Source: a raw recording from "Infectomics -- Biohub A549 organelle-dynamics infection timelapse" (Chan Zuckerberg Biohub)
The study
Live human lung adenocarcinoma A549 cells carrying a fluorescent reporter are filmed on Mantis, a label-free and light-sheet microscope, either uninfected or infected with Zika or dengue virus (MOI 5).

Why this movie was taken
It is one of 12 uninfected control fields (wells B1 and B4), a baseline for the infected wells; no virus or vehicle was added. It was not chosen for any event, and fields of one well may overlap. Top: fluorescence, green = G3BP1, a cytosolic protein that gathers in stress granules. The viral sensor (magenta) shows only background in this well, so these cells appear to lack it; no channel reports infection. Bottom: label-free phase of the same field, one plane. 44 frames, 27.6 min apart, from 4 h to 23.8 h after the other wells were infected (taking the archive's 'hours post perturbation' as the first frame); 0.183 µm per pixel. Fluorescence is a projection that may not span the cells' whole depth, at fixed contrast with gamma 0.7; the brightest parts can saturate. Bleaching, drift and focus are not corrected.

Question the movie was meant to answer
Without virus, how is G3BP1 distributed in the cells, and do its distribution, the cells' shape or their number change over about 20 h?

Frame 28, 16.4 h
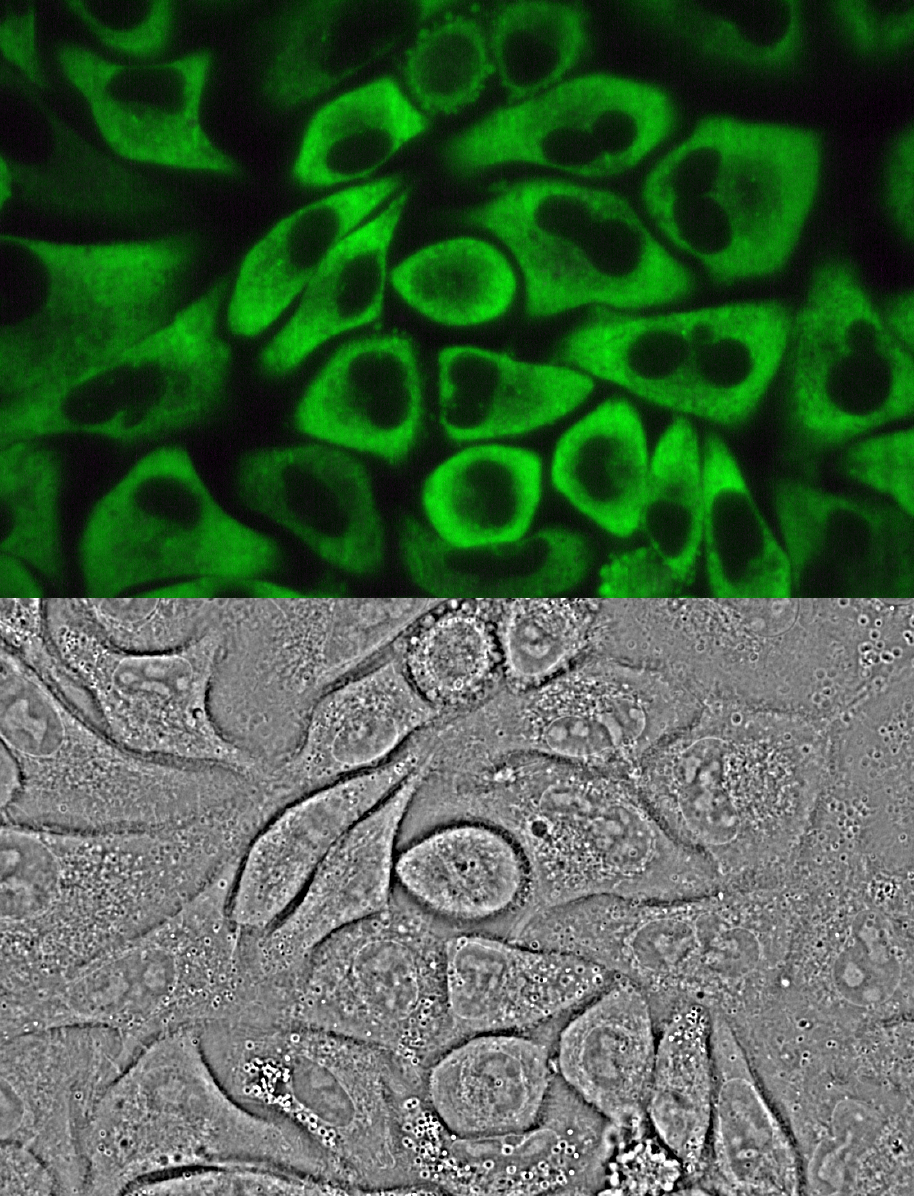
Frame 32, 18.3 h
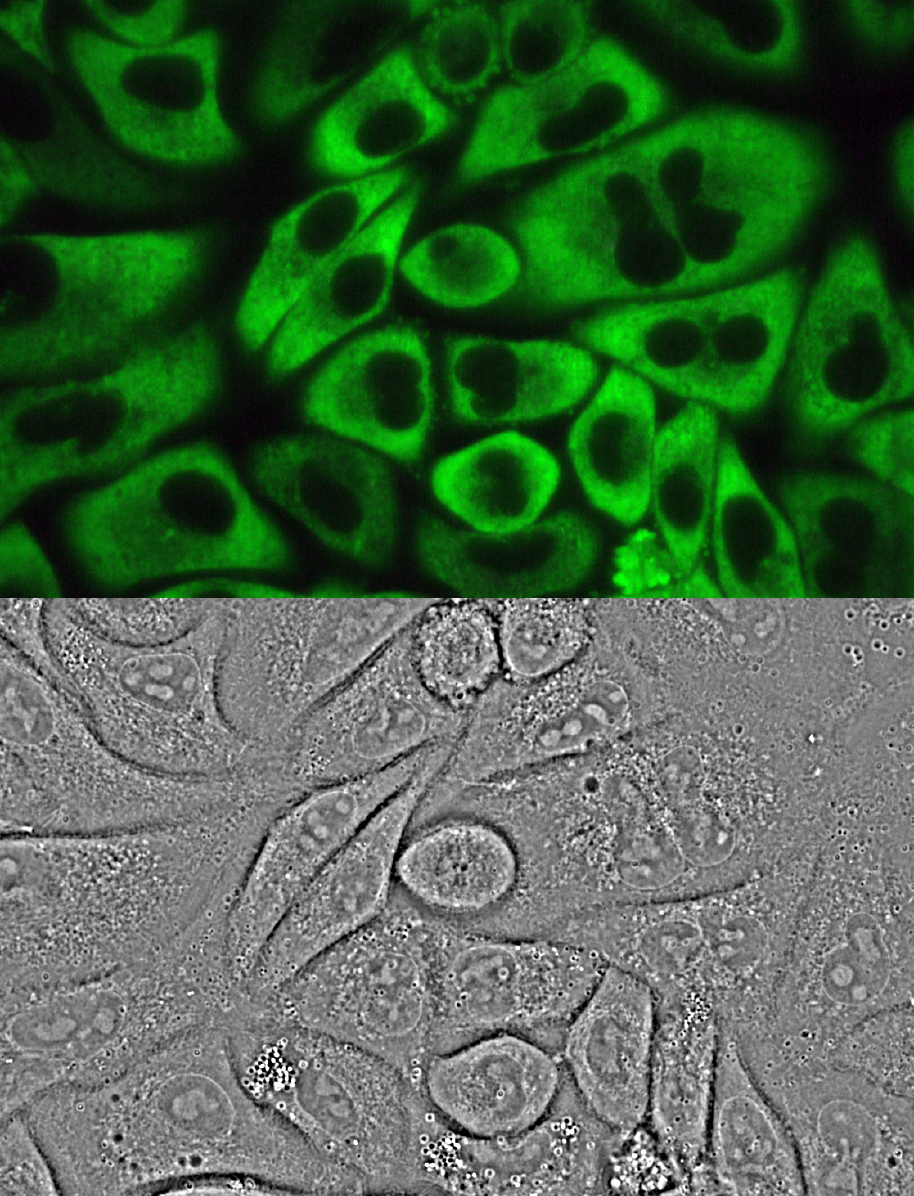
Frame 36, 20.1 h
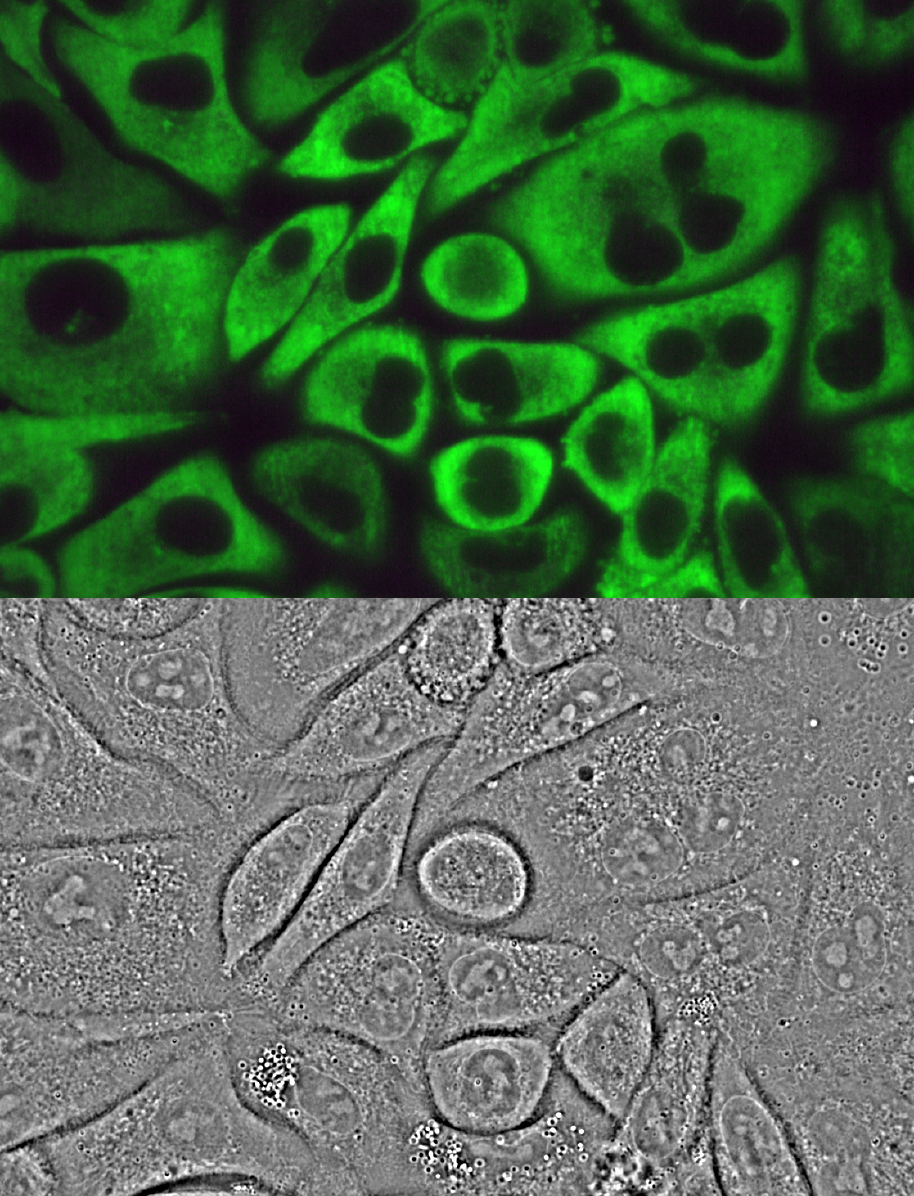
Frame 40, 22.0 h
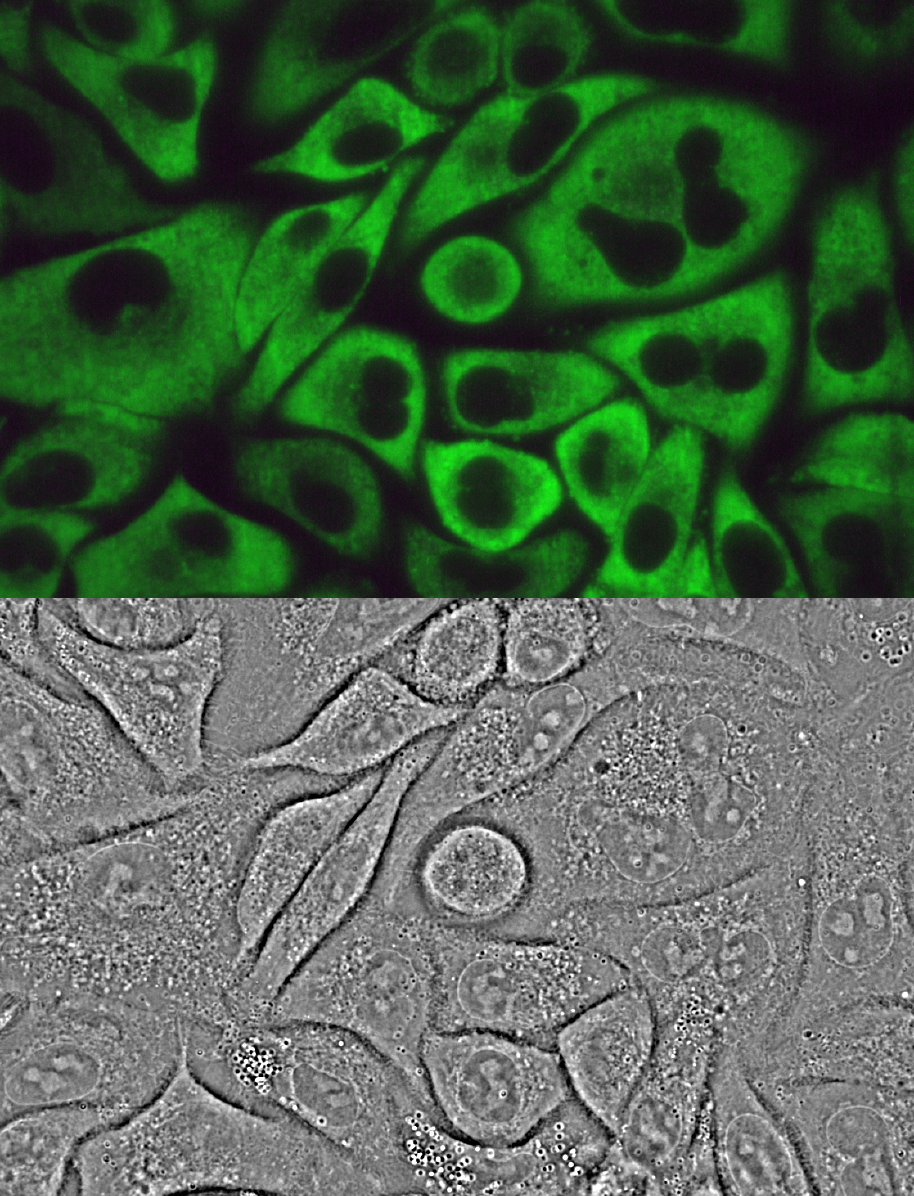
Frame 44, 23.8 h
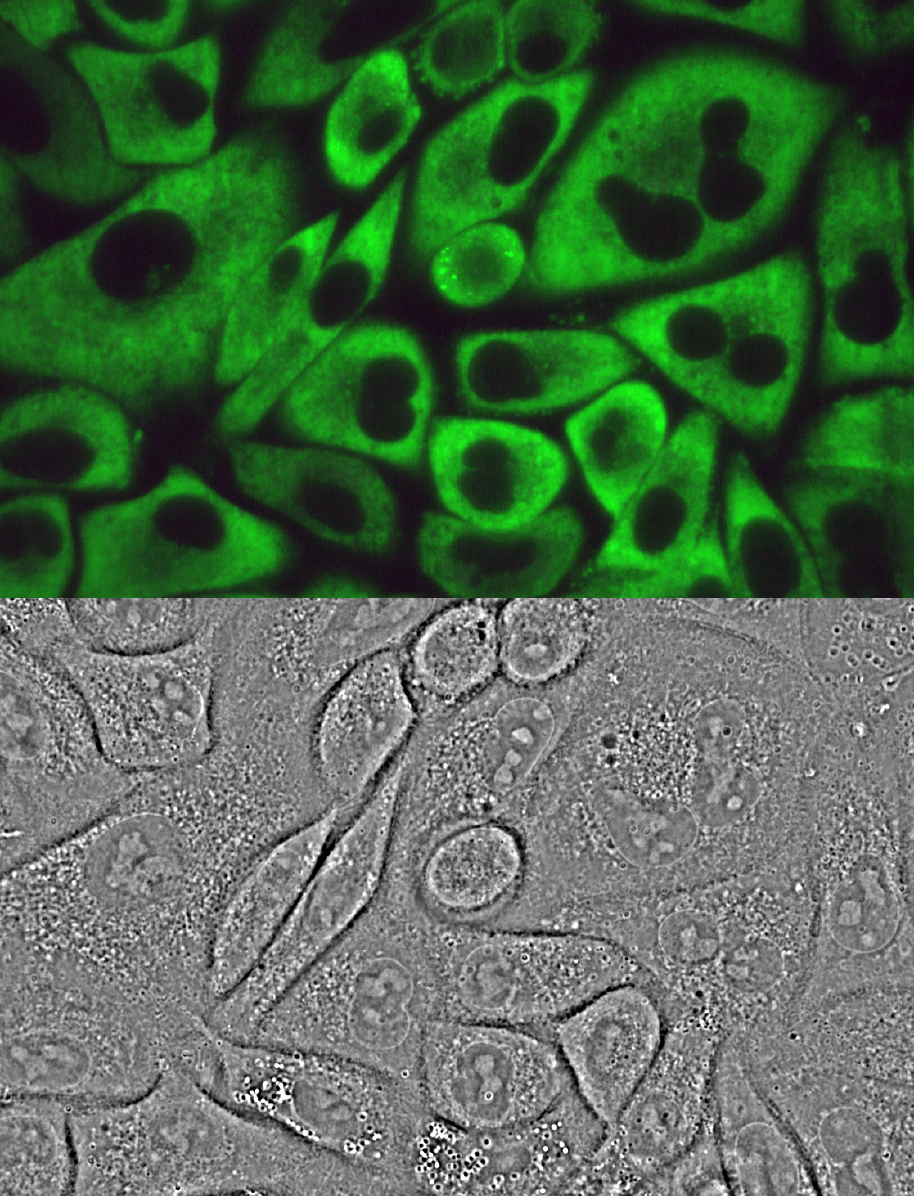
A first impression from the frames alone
Two of three daughters become one binucleate cell again within about 2 h of separation. Seen: a G3BP1-free gap separates the two at 16.4 h, their cytoplasm is largely continuous at 16.9 h, and the remaining cleft is gone by 17.4 h. The cell stays merged to the end with two lobed nuclei. The third sister stays separate, so the outcome differs within one division. Inferred: incomplete abscission with furrow regression; true fusion is an alternative. The sequence binucleate, three-way split, binucleate could perpetuate abnormal ploidy.

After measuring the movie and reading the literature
Two of three newborn sister cells rejoin
In one filmed case, an untreated giant lung-cancer cell with two nuclei split into three daughters, and within about two hours two of them appeared to become one two-nucleus cell again while the third stayed apart.

What cannot be tested comes first: there is no membrane, midbody or DNA marker and no dye-transfer test, so the mechanism below is inferred, and the claim covers one event.

An uninfected A549 giant with two nuclei is rounded for mitosis at 14.6 h and by 15.5 h has been cut into three cells. Three dark clefts meet at one hub in G3BP1 fluorescence, and the phase plane shows matching grooves. For three frames all three persist. At 16.9 h the cleft between the lower and right daughters is gone except for a thin slit at its outer end; by 17.3 h that is gone too. The joined cell has one smooth outline and two lobed nuclei to 23.8 h. So 1 of 3 borders in 1 of 1 three-way divisions disappeared.

The brightest path between the two cells rose from 0.14-0.29 to 0.45, 0.66 and 0.82 over three frames, then stayed at 0.68-0.82. Over frames 26-33 the third sister's border with the right daughter stayed at 0.17-0.39; one bipolar pair in the field stayed at 0.14-0.23 through frame 31. Against this, the third sister later reads up to 0.62 as cells press together, the bipolar control has outliers, the measure is high for a touching pair in another movie (0.95-1.17), and the two halves keep different brightness. The number alone is therefore not proof; the vanished cleft in both channels carries the claim.

The fluorescence is a projection that may not span the cell's depth. It could hide a bridge before merging, or make overlapping cells look continuous. The single-plane phase image argues against overlap but does not exclude it.

I favour incomplete abscission with regression of one furrow. Support comes from the short delay, the sister relationship and the opening that includes the hub while a slit remains outside. True fusion is possible. The first reader's idea that the cycle perpetuates abnormal ploidy is untested: the merged cell does not divide again, its chromosomes are unseen, and the mother's own origin was not filmed.

None of five other movies showed the sequence (0 of 5, coarse sampling); two bipolar pairs were ambiguous and are not counted.

The record has no paper and says nothing on division. The sequence is already in print: an asbestos-treated multinucleated RPE-1 cell divided into three that fused to leave two (PMC4891019). Spontaneous tripolar mitosis with cytokinesis failure is reported in untreated MCF10A (PMC13325660). What is left is one clear example in untreated A549: useful as a note on the controls, not a new phenomenon.

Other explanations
1) True fusion of two fully separated sisters, about 14%. For: apparently full-length gap for three frames. Against: newborn sisters only, soon after division. Not testable without a midbody or membrane marker.
2) Overlap or tight contact of two still-separate cells, about 8%. For: fluorescence is a projection; the two halves keep different brightness; the continuity measure can be high for touching cells. Against: the single-plane phase groove also vanishes, the outline becomes smooth, no bright overlap band is seen, and it lasts to the end.
3) Furrow never complete through the cell's depth (always one cell below or above the shown slab): a shallow form of the favoured explanation and not separable from it here.
4) Splice, drift or contrast artefact, under 2%: neighbours are continuous between frames and no duplicated frame was found.

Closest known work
Nearest, PMC4891019 (opened): time-lapse of chrysotile-treated RPE-1 and LC-HK2 lung cancer cells. Fig. 3F legend: a multinucleated RPE-1 cell entered multipolar mitosis and divided into three cells that fused to give two daughters; Fig. 3E: three cells, two of which fused, then cytokinesis failed. The legends suggest those figures show the same sequence. Differs: asbestos treatment with a fibre in the bridge, RPE-1 rather than untreated A549, phase contrast. Left as new: only one example in untreated A549 with a cytosolic marker.
PMC13325660 (opened by keyword): spontaneous tripolar mitosis in untreated MCF10A, with cytokinesis failure during or after it giving polyploid progeny. Same principle; no two-of-three time course in the passages read.
PMC6721694 (opened by keyword): heat-stressed MGC-803 and MCF-7; cytokinesis failure or fusion gives polyploid cells prone to multipolar division, bridges visible.
PMC2289843 (opened by keyword): multipolar mitoses in tumour lines; no matching merger in passages read.
Not opened, openings only: PMC9957731, PMC5355243, PMC3208627, PMC3071733.

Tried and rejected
First bottleneck measures used hand-set points that sometimes fell on dim areas or outside cells, giving discordant values; replaced by points snapped to bright cytoplasm, which still fails for some late frames. Threshold segmentation for area and integrated G3BP1 conservation joined neighbours and was dropped, so conservation on merging is untested. Nuclear areas were recovered only patchily; no ploidy claim. A cluster of four daughters in the Zika movie proved to be two neighbouring bipolar divisions. The pairs in B1_001000 and B4_001001 were not counted as repeats because the measure cannot tell contact from merger there.

